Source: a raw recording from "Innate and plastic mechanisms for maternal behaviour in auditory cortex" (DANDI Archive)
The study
The authors image calcium in excitatory or inhibitory neurons of the auditory cortex of female mice while playing pure tones, recorded pup distress calls, and calls morphed to be faster or slower. They ask how much of the cortex's sensitivity to pup calls is innate, and how experience with pups and oxytocin shape it.

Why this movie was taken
It is one of many recordings, made to collect neuronal responses to different sounds. Here trains of 11 kHz tones at several repetition rates were played; sound times are not stored. The session name contains 150, 50, 350, 550 and 950, perhaps intervals in ms, but this is not explained. The mouse is a C57BL/6 female whose pup experience is not described. Single grey panel: in vivo two-photon imaging of a calcium indicator (type not recorded) in excitatory neurons; a cell brightens as calcium rises with firing. 230 frames, about 0.26 s apart, cover 58.62 s, an excerpt (raw frames 884-1117 of 1620); 0 s is the start of the clip, not of the recording. A 5-frame (1.3 s) running mean and slight smoothing blur brief events; flickering grain is photon noise. Contrast is fixed; motion and bleaching are uncorrected. Scale is not recorded, and the picture may be rotated or mirrored. The clip was not chosen for its content and may be uneventful.

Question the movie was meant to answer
Do excitatory neurons in this field change their calcium signal during the recording, and if so which ones and when?

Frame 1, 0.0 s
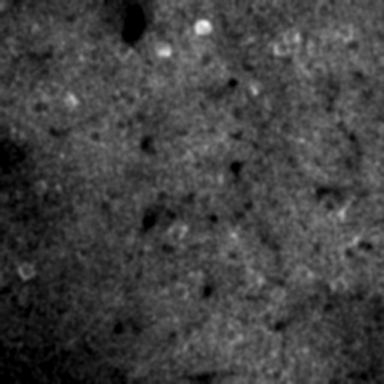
Excitatory neurons of the auditory cortex lie here in a dense felt of dendrites and axons, the neuropil, which supplies most of the diffuse indicator signal. Thalamic and local inputs depolarise these cells. When they spike, calcium enters through voltage-gated channels and the indicator brightens, then fades over hundreds of milliseconds or longer as calcium is cleared. In other auditory cortex recordings, only a sparse subset answers a given tone, and responses often weaken at fast repetition rates through synaptic depression and inhibition. The 11 kHz trains probe this rate sensitivity, but without sound times no single rise can be tied to a tone.

At the start most of the population looks quiet: few somata stand out from the neuropil. Several cells appear as rings, with indicator in the cytoplasm and a dim nucleus, the usual look of healthy labelled neurons. Two compact somata near the large dark void are much brighter and look filled. They may be firing, or may simply hold more indicator, including in the nucleus; one frame cannot separate these. The sharp dark voids are probably blood vessels, whose plasma and red cells carry no indicator, and some smaller ones may be unlabelled cell bodies.

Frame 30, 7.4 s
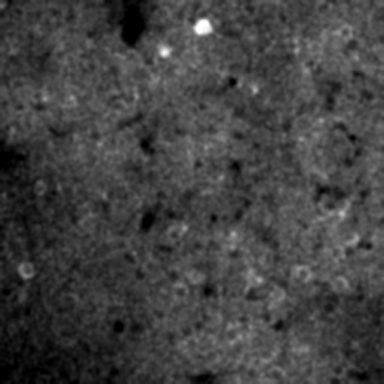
One excitatory neuron below the centre of the field probably fired a burst: its tapering cell body and a straight process, likely a dendrite, brighten together by 1.3 s, are strongest around 2.6–3.3 s, persist at 3.6 s and have largely faded by 4.9 s. Back-propagating spikes opening dendritic calcium channels would light both compartments, as would a dendritic calcium spike; the running mean hides which came first. Landmarks stay in place throughout, so a focus shift is a poor explanation.

A small crescent below the large void carries a separate, briefer transient: it appears at 3.3 s, peaks at about 4.4 s and has mostly faded by 5.1 s, with a weaker return at 6.1–7.2 s. It is too thin for a whole soma and is probably a dendrite.

The paired ring-shaped cells near the upper edge are bright at 0 s but much dimmer by 1.3 s, consistent with the tail of a transient as calcium is cleared. The brighter of the two filled somata rises further by 6.1 s and stays high at 7.4 s. Its neighbour dims briefly at 6.1 s with a tiny tissue shift, but the rise outlasts that shift, so calcium is the likelier cause. Activity therefore appears sparse and staggered between cells, without a field-wide surge.

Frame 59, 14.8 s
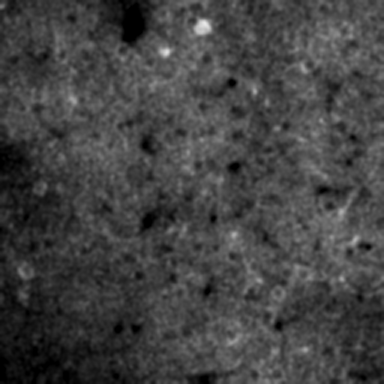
The whole field brightens slightly and together between 8.7 and 10.5 s, by about 6% at its 9.5 s peak, then returns to baseline by about 11 s. Landmarks do not move and fine texture is unchanged, so this is probably a shared calcium rise in the neuropil, driven by common thalamic or cortical input. A ring-shaped soma at the lower right brightens with it, standing out at about 9.2–9.5 s and fading after 10.8 s. In visual cortex, neuropil responses are likewise stronger and more reliable than those of neighbouring somata [PMC5519560]. A tone or spontaneous activity could drive this one.

A very small compartment above the centre of the field shows the clearest local transient: faint at 10.0 s, intense at 11.3 s, weaker at 12.3 s and gone by 13.6 s. It is much smaller than the ring-shaped somata, so it is probably a dendrite crossing the plane end-on, or a large bouton. Spikes from a cell body above or below the plane, or a local dendritic calcium spike, could produce it; no soma lights up beside it. It outlasts the peak of the shared rise.

The brightest filled soma dips at about 9–10 s, rises again near 11.5 s, then dims by 14.8 s, as expected if calcium rises and falls with successive bursts.

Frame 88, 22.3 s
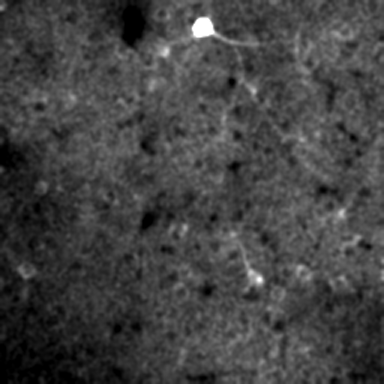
The brightest soma beside the large void almost certainly fires a strong burst between 21.0 and 22.3 s, the largest calcium rise so far. It saturates the display, so its peak is unknown. Thin processes, probably its dendrites, become visible at the same time, one curving away from the soma, others fainter. Back-propagating spikes opening dendritic calcium channels would explain this. The neighbouring filled soma barely changes, so a focus shift is a poor explanation. This cell looked dimmer and slightly ring-like at 18.4 s, so its earlier changes were smaller than this one.

The tapering neuron below the centre brightens at 19.7 s, weakens by 21.0 s and is brightest at 22.3 s, with its process. This repeat supports the earlier reading of firing. It jumps about a second after the brightest soma, so the two bursts are not simultaneous.

The crescent below the void that was active near 4.4 s fires up again, more strongly, at 16.1–17.4 s and is gone by 18.4 s. A repeated transient at one fixed spot favours calcium in a dendrite over a passing particle. One of the upper-edge rings bright at 0 s also reappears faintly near 20.7 s, during a slight rise of the whole field. Most of the population stays quiet.

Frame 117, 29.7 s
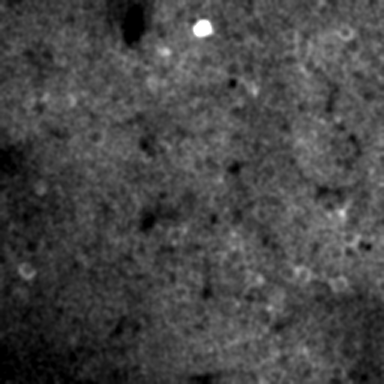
The tapering neuron below the centre fires its strongest burst yet: its soma and thick process saturate the display by 23.0 s, the soma falls sharply by 24.8 s, is faint at 26.1 s and has nearly merged with the neuropil by 27.1 s. At the peak the process forks: short branches spread at its tip, and a long thin branch runs from it toward the small cell at the right, probably a dendrite filling with calcium. Spikes invading the dendrites would explain this. The process is down to about a third of its rise by 24.1 s, while the soma is still near its clipped maximum. Thin dendrites have more membrane per volume and clear calcium faster, but saturation also exaggerates how long the soma stays high.

The bright soma beside the void peaked earlier. Its dendrites have faded by 23.0 s while the soma stays bright and shrinks back gradually through 28.4 s. The staggered peaks argue against a single shared drive at 22.3 s. This soma rises again from about 29.0 s without visible dendrites, perhaps a smaller burst. The neuropil across the field begins to brighten at the same time, by about 5% at 29.7 s, so the cell may be joining a shared input; a slight shift of the tissue makes this rise less secure than the one near 9.5 s. Most other neurons show no clear transient.

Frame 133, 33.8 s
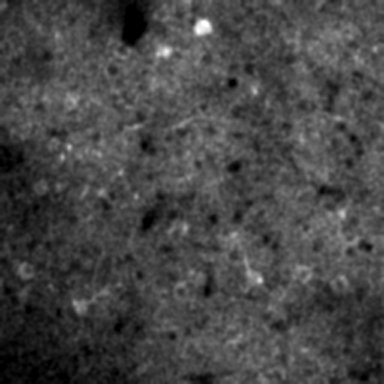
Several neurons and stretches of neuropil become active together here, a shared event rather than staggered single-cell bursts. After the field-wide rise of 29–30 s has faded by 32.3 s, the neuropil brightens again by about 5% at 33.8 s. The tapering neuron below the centre begins another transient: its process is visible at 33.0 s, and soma and process stand out at 33.8 s. By then a previously inconspicuous neuron at the lower left also shows its soma and a branching process, while thin dendrite-like segments above the centre brighten from 33.0 s. Scattered puncta at the left, probably dendrites crossing the plane or boutons, strengthen too. Common synaptic input, from a tone or a spontaneous cortical up state, could recruit them all; no sound time can decide.

A ring-shaped cell near the upper right fades and small voids change, so a small change of depth may contribute. But vessels and filled somata keep their places, and most of the background texture is nearly unchanged, which favours calcium for the objects that light up.

The upper-edge ring seen near 20.7 s shows faintly again near 30.7 s, also with the neuropil. The brightest soma dims after 31.7 s, consistent with calcium clearance, while its filled neighbour brightens modestly.

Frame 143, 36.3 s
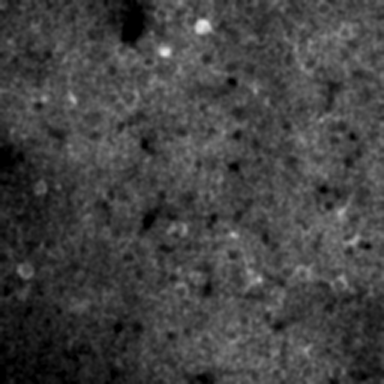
The shared event ends within one to two seconds, and calcium clearance explains most of it. The thin dendrites above the centre and the left-hand puncta weaken together from 34.6 s and are mostly gone by 35.1 s. The lower-left soma peaks at 34.3 s, has lost more than half of its rise by 35.1 s, and leaves a faint trace until about 36 s. The neuropil across the field sinks back over the same two seconds. This graded order, fine processes first and the soma last, fits calcium clearing from small volumes fastest, although weak signals also vanish sooner. The filled soma near the void changes from two-lobed to a single round profile and a ring near the upper right reappears, so a small change of depth may add to the loss; the landmarks do not shift sideways.

The tapering neuron peaks slightly later: soma and process strengthen to about 34.8 s, remain clear at 35.1 s, then fade by 36.3 s. This supports another genuine, moderate burst followed by clearance. A curved process below the void appears at 35.1–35.8 s at the spot of the crescent seen earlier, probably a further, weaker transient in the same dendrite. The brightest soma keeps dimming.

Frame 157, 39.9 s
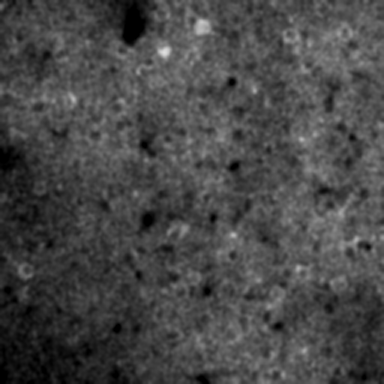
The cell bodies are mostly quiet until 39 s; then the neuropil across the field brightens together, by about 7% at 39.9 s. The tissue has not yet moved, so this is probably shared synaptic input rather than refocusing. An upper-right ring emerges at 39.4–39.9 s, in the place of the ring seen faintly near 20.7 and 30.7 s, and again in step with the neuropil; this neuron may be recruited by the same input.

The brightest soma near the void dims further until about 38.1 s and then stays low, consistent with calcium clearing after its earlier firing. Its filled neighbour ends about as bright as it began.

The clearest brief local signal comes from two tiny compartments right of centre. Both brighten at 37.6 s; one persists at 38.1 s and has faded by 38.7 s, while the other returns weakly at 39.4–39.9 s. They are probably boutons or dendrites crossing the plane, carrying small calcium transients, but movement through focus could look the same. A thin straight process below the centre, probably that of the tapering neuron, shows at 38.4–38.7 s and is lost by 39.9 s, without a clear somatic rise.

A left-hand cell fades and the lower-left soma changes from filled to a ring, so some drift in depth is possible, and the fading of the small right-hand cell need not mean falling calcium.

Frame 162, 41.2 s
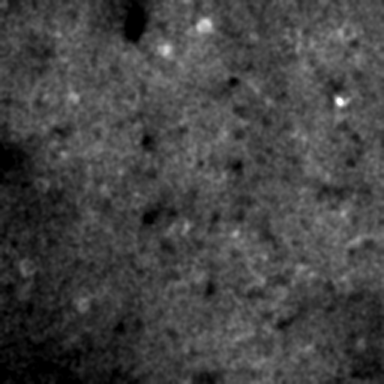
The field-wide rise of the neuropil peaks at about 40.2 s, before the tissue starts to move, and fades as a displacement begins near 40.7 s. Shared input probably drives the rise; the animal may then have moved, though nothing here reports behaviour.

A compact structure at the upper right, beside a probable vessel, lights up as the plane shifts. A faint crescent appears at 40.2 s and strengthens at 40.4 s. From 40.7 to 41.2 s it is intense, with a short curved extension. A small neuron or dendrite firing a burst could load with calcium this fast, since the running mean stretches even an abrupt rise over about a second. But the adjoining dark void shortens as the structure emerges, so a bright object sliding into focus is at least as likely, perhaps a filled neuron or an autofluorescent perivascular cell. Decay while the surroundings stay the same would favour calcium.

Elsewhere the upper-right rings blur and the filled soma nearest the large void softens. A ring emerges at the lower left in the place of the neuron that lit up near 34 s, so the shifted plane probably cuts the same cell through its nucleus. These mixed changes, with a slight shared sideways shift, fit brain movement.

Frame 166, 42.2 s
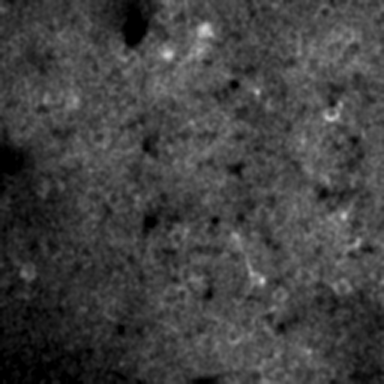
The tissue keeps moving through the imaging plane, and this accounts for most of what changes. The compact structure beside the probable vessel fades after 41.5 s as a ring appears just below it. Both show at 41.7 s, where the running mean may blend two positions, and by 42.2 s the ring remains with a short stub. This is probably one excitatory neuron, first cut near a dendrite or the edge of its soma, then through its dim nucleus. That makes my perivascular-cell suggestion less likely. The neuron may still hold raised calcium, but fading while the plane moves is not evidence of clearance.

Shared displacement of the void and filled somata, the loss of a lower-left ring and the emergence of rings at the lower right support movement. So does a soma that appears from 42.0 s just below the farther filled one, as the field jumps. The tapering neuron below the centre shows its soma and thin process again, faintly at 42.0 s and clearly at 42.2 s. It may be starting another burst, but refocusing could reveal it too; a further rise and slow decay in a steady plane would favour firing.

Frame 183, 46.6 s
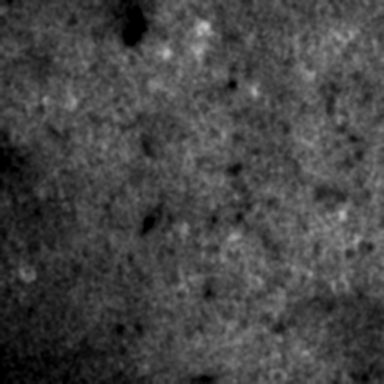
The tapering excitatory neuron below the centre probably completes another moderate burst, then falls quiet. Its soma and process brighten further to about 43.3 s. By 43.8 s the process has almost vanished while the soma is still faintly visible, and by 45.1 s the soma has nearly merged with the neuropil. The tissue stays displaced, but at a nearly constant position from 43.0 to 46.1 s, so this decay favours calcium clearance, faster in the thin dendrite than in the soma. Some movement in depth remains possible: a small ring beside this cell also disappears.

The soma just below the farther filled one stays visible from 43 s until the tissue starts to return after 46 s. Its long, steady presence while the plane is displaced suggests a cell brought into focus rather than a burst.

The upper-right ring is faint by 43.0 s and gone by 43.8 s. The adjoining void is long again by 46.6 s, reversing the change seen when this neuron appeared, so movement into and out of the plane probably explains much of its brief visibility. A burst is still possible.

The small right-hand cell shows its short process best at 43.8 s and stays visible, without a clear transient. The rest of the population shows no coordinated rise.

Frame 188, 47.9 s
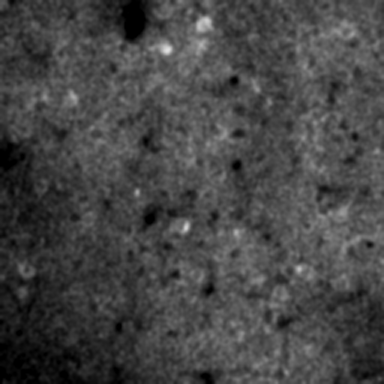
The tissue moves back past its usual position, so most changes here need not be firing. The large void and both filled somata shift together. Elsewhere, an elongated void becomes rounder, other voids appear, and rings emerge at the lower right while one near the lower edge is lost. The field also brightens slightly as a whole, but a change of depth during this shift could do that.

Against that background, one soma just below the centre, beside the elongated void, is the best candidate for a calcium rise. It is a faint spot at 46.6 s, brightens steadily from 47.1 s and by 47.9 s is compact, with a strong crescent on one side and a dimmer body on the other. Calcium in cytoplasm curving around a dim nucleus would give this shape, but so would the plane sliding into the cell. No dendrite lights up with it, so firing is less secure than in the tapering neuron's earlier bursts. The filled soma nearest the large void also brightens and sharpens, back to its level before the displacement, so refocusing is the likely cause. The soma below the farther filled one fades.

A tiny punctum left of the centre, separate from the compartment that flashed near 11 s, emerges after 47.1 s, perhaps a bouton or dendrite. Slow decay in a steady plane would favour calcium.

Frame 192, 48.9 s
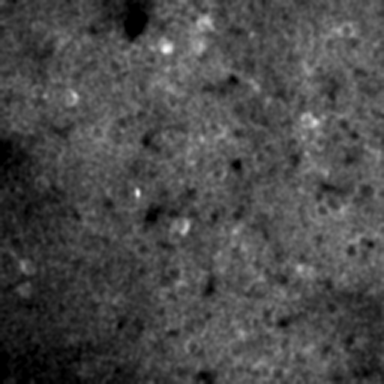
A ring-shaped excitatory neuron on the right, level with the upper part of the tissue, is the newest candidate for firing. It is hard to separate from the neuropil through 48.4 s, emerges at 48.6 s and by 48.9 s has bright cytoplasm, strongest on one side, around a dimmer nucleus. Spike-driven calcium entry could do this, but no dendrite lights up with it. The plane is also still shifting: an upper-right ring sharpens, a lower-left ring becomes filled, and small voids fade or appear elsewhere.

The tiny punctum left of the centre keeps strengthening and is brightest at 48.9 s, while nearby tissue changes little. A local calcium rise in a bouton or end-on dendrite is plausible, though an object this small needs little movement to enter focus.

The soma beside the elongated void becomes more ring-like but hardly dimmer overall, so there is no sign yet of calcium clearing after its suspected burst. Across the field the neuropil begins to climb at the end of the interval; whether this is shared input or the moving plane cannot be told yet.

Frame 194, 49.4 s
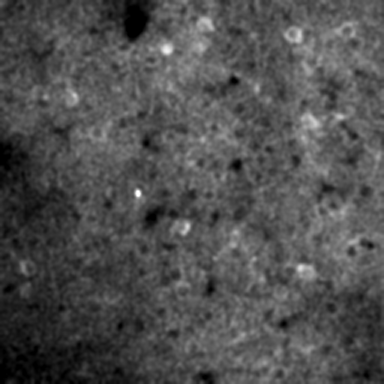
The whole field brightens steeply between 48.9 and 49.4 s, well beyond the earlier shared rises, and several somata brighten within it. Shared synaptic input filling the neuropil with calcium would explain this. The plane is displaced and moving slightly, which may add to it, but the filled somata do not brighten in proportion, so it is not simply a gain in light.

A ring-shaped excitatory neuron near the upper right is now the strongest candidate for a fresh burst. It is not distinguishable at 48.9 s, faint at 49.1 s and clearly outlined by 49.4 s, with bright cytoplasm around a dim nucleus. It lies where a ring accompanied the neuropil rise near 40 s. The neighbouring ring barely changes, which favours spike-driven calcium entry over a shift of the whole area. A second soma, at the lower right, brightens steadily over the same half second; this is the cell that brightened with the neuropil near 9.5 s, so common input to both is plausible.

The right-hand ring flagged at 48.9 s loses its outline without brightening further, so focus now explains it better than firing. A short segment beside it, perhaps a dendrite, brightens from 49.1 s. The tiny punctum left of the centre stays intense, while the soma by the elongated void is little changed.

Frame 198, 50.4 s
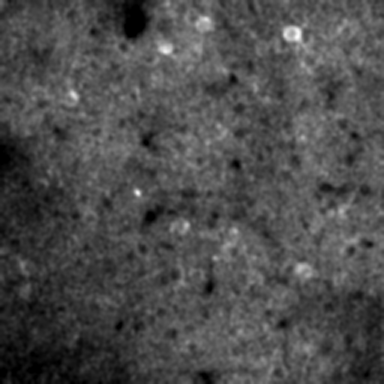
The field-wide rise peaks at about 49.7 s, roughly 20% above the starting level and the largest of the clip, and is already falling by 50.4 s. The ring-shaped excitatory neuron near the upper right probably fires a burst within it: its cytoplasm brightens from 49.4 to 50.2 s and stays intense through 50.4 s, while the nucleus remains dimmer. A thin process runs from its lower edge, clearest at about 49.7–50.2 s and perhaps a dendrite carrying calcium from back-propagating spikes. The lower-right soma and the punctum left of the centre peak together at 49.7–49.9 s, then dim with the neuropil. This timing supports shared recruitment, probably by a common input, of cells that then fade at their own rates. Movement may still add to the size of these changes, since the field is displaced and the upper-right neighbour ring is lost by 50.4 s.

Movement explains other changes better. The right-hand soma dissolves into the neuropil by 50.2 s. It appeared and vanished so abruptly that it was probably in view for only about half a second, too brief for ordinary calcium clearance. The segment beside it is also gone at 50.4 s. A left-hand ring becomes a compact wedge and voids at the right join up.

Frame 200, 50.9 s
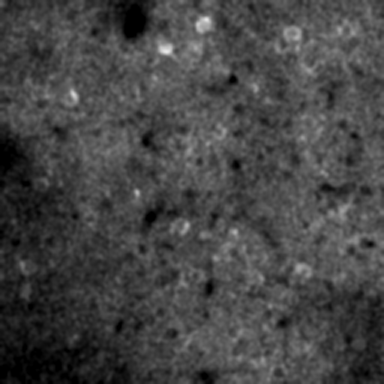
The upper-right excitatory neuron is losing its bright signal, probably because calcium is being cleared after its burst. Its cytoplasm is intense at 50.4 s, weaker at 50.7 s and less than half as bright above its surroundings by 50.9 s, while its ring keeps nearly the same place and size. The tissue stays at an almost constant offset over this half second, so the fall is not simply a return of the plane, although the neighbouring ring is visible again and faint rounded outlines appear just below, which allows some change in depth. The neuropil across the field and the lower-right soma sink at the same time, as expected when a shared input ends.

The filled soma farther from the large void stands out more over the same half second, largely because the neuropil around it dims; its own brightness changes little, so it gives no evidence of a new calcium rise.

The left-hand wedge opens into a ring, compatible with movement. The punctum left of the centre fades further, in step with the neuropil.

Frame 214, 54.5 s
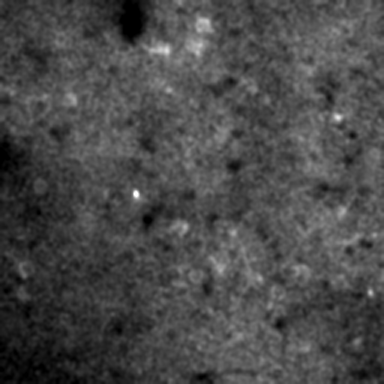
The tiny compartment left of the centre probably carries two further calcium transients, after the one that peaked near 49.9 s. It is dim at 50.9 s, intense at 51.5–52.2 s, weaker by 52.7–53.2 s, then intense again by 54.5 s. The first rise comes while nearby vessels and filled somata hold their outlines, which favours calcium entry into a bouton or end-on dendrite; repeated spikes or local synaptic input could drive it. The second rise is less secure, because by 54.0 s small voids blur and the filled soma nearest the large void spreads into an elongated profile, so the plane has shifted. The neuropil also brightens across the field by 54.5 s, by about 5% within two seconds; dark voids brighten as much, so here movement may explain it.

The upper-right neuron's ring fades smoothly, faint at 51.5 s and lost by about 52.2 s. A fast rise followed by a graded fall over two seconds fits a calcium transient.

The soma just below the farther filled one, seen while the tissue was displaced at 42–46 s, returns at 52.2–53.2 s, almost vanishes by 54.0 s and returns at 54.5 s. Coming and going with the plane, it is more likely refocused than firing. Two new puncta on the right at 54.5 s accompany the shift.

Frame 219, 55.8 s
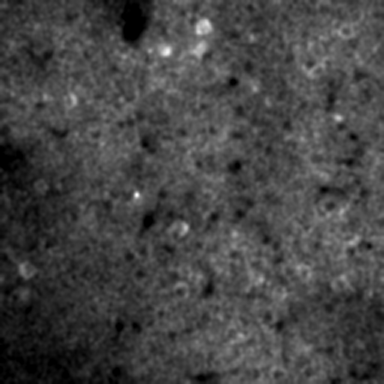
The field-wide brightening peaks at about 54.8 s and fades by 55.8 s, and several small structures fall with it. The compartment left of the centre stays intense through 55.3 s, then shrinks and dims by 55.8 s; calcium clearance is plausible but unproven. The two right-hand puncta separate in time: the lower one is nearly lost by 55.3–55.5 s, so abruptly that it was probably in view only for an instant, which favours movement. The upper one stays bright until about 55.5 s and then weakens gradually, more like calcium. All three are probably boutons or end-on dendrites.

The plane also settles back, clouding these decays. The filled soma nearest the large void contracts from an elongated to a compact round profile, vessels sharpen, and rings reappear at the upper right. The soma beside the elongated void regains its ring and crescent and is as bright at 55.0 s as at 48 s, near a peak of the field-wide signal; shared input or refocusing could both do this. The soma just below the farther filled one is at its brightest near 55.3 s. A tapered patch below the centre fades by 55.3 s, as the tapering neuron's process shows faintly beside it. No soma shows a convincing new burst.

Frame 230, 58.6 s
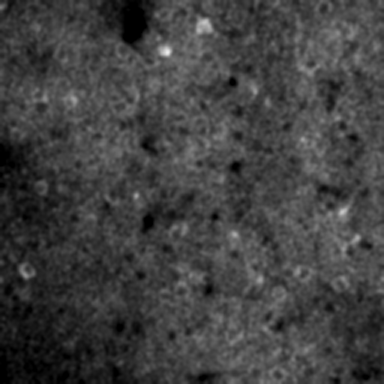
The excitatory population ends the clip without a convincing new burst, and the neuropil sinks back to its starting level. The soma just below the farther filled one, which has come and gone with the plane since 42 s, dims by 56.8 s and is lost by about 57.6 s. Calcium clearance would fit this fade beside a steady filled neighbour, but the tissue is also settling back toward its original position: the lower-left soma opens from filled to ring-like and upper-right rings change. The compartment left of the centre falls fastest by 56.3 s and then lingers as a faint point, consistent with its last transient decaying, though focus may contribute.

The small right-hand cell with its short process stands out again from about 57.3 s and stays visible at 58.6 s, as it did through the steady first part of the clip, so the return of the plane explains it well.

Across the clip, the tapering neuron's repeated bursts and the filled soma's large rise near 22 s remain the strongest evidence of firing by single cells. Bursts of single cells are sparse and mostly staggered. Against them stand brief rises of the whole neuropil, clearest near 9.5, 33.8 and 40.2 s and largest near 49.7 s, which suggest shared input. Without sound times they cannot be assigned to tones.

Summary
Excitatory neurons take in thalamic and cortical input through dendrites embedded in neuropil. Spikes open calcium channels, so the indicator brightens, then fades as calcium is cleared. Here most cells stayed near baseline while a few burst at different times. The tapering neuron below the centre lit its soma and dendrite-like process near 2.6 s, its soma again at 19.7 s, both most strongly at 22.3–24 s with branches visible, moderately at 33.8–35.1 s, and probably at 42.2–43.3 s. The brighter filled soma near the large void rose several times, most sharply at 21.0–22.3 s with thin processes, again from 29.0 s, then fell until about 38.1 s. A crescent-like dendrite below the void was active near 4.4 and 17 s. The neuropil of the whole field also rose briefly by about 5–7% near 9.5, 29.9, 33.8 and 40.2 s, by about 20% near 49.7 s, and again near 54.8 s. A lower-left neuron, fine processes and puncta joined the 33.8 s rise. From 40.7 s the tissue moved, clouding later changes, including an upper-right ring bright at 49.4–50.9 s. A tiny compartment left of centre peaked near 49.9, 52.0 and 55.0 s. By 58.6 s the field resembled its quiet start.

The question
Largely answered: some excitatory neurons very probably changed their calcium signal. The best evidence is the brighter filled soma at 21.0–22.3 s, when its processes appeared while its neighbour barely changed, and the tapering neuron's repeated rises, peaking at 22.8–23.8 s. Both came while the tissue held still. Shared neuropil rises add a population signal; those at 9.5, 33.8 and 40.2 s came before any large movement, while those at 49.7 and 54.8 s are partly confounded by it. A lower-right ring brightened with the rises at 9.5 and 49.7 s. Quiet cells may have fired below detection. Without sound times, neither responses to 11 kHz tones nor rate preference can be established.

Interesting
1. The neuropil rises near 9.5, 29.9, 40.2 and 49.7 s are multiples of about ten seconds apart, with only a weak rise near 21 s and others off this beat at 33.8 and 54.8 s. A recording of the same field during 32 kHz trains, and one from another mouse during 11 kHz trains, contain similar rises, several about ten seconds apart; in the first the same lower-right ring brightens with the neuropil. Repeated sounds could drive them, and in visual cortex neuropil responses are more reliable than those of adjacent cells [PMC5519560]. Moderate confidence in shared activity, low that tones caused it. Logged sound times would test it.

2. The tapering neuron's process faded before its soma in the bursts near 23 and 43 s, but not clearly near 2.6 s. Thin dendrites may clear calcium faster, though saturation, weaker signal and movement could mimic this. Unsure of the cause. Fast, unsaturated imaging of soma and dendrite in a motion-corrected plane would test it.

3. A lower-left neuron, thin processes and left-hand puncta appeared together at 33.0–34.6 s, with the neuropil. Landmarks stayed in place and the background texture barely changed, arguing against a large shift but not a small change in depth. A shared input or up state is likely; moderate confidence. A second, calcium-insensitive marker plus field-potential recording could separate these.

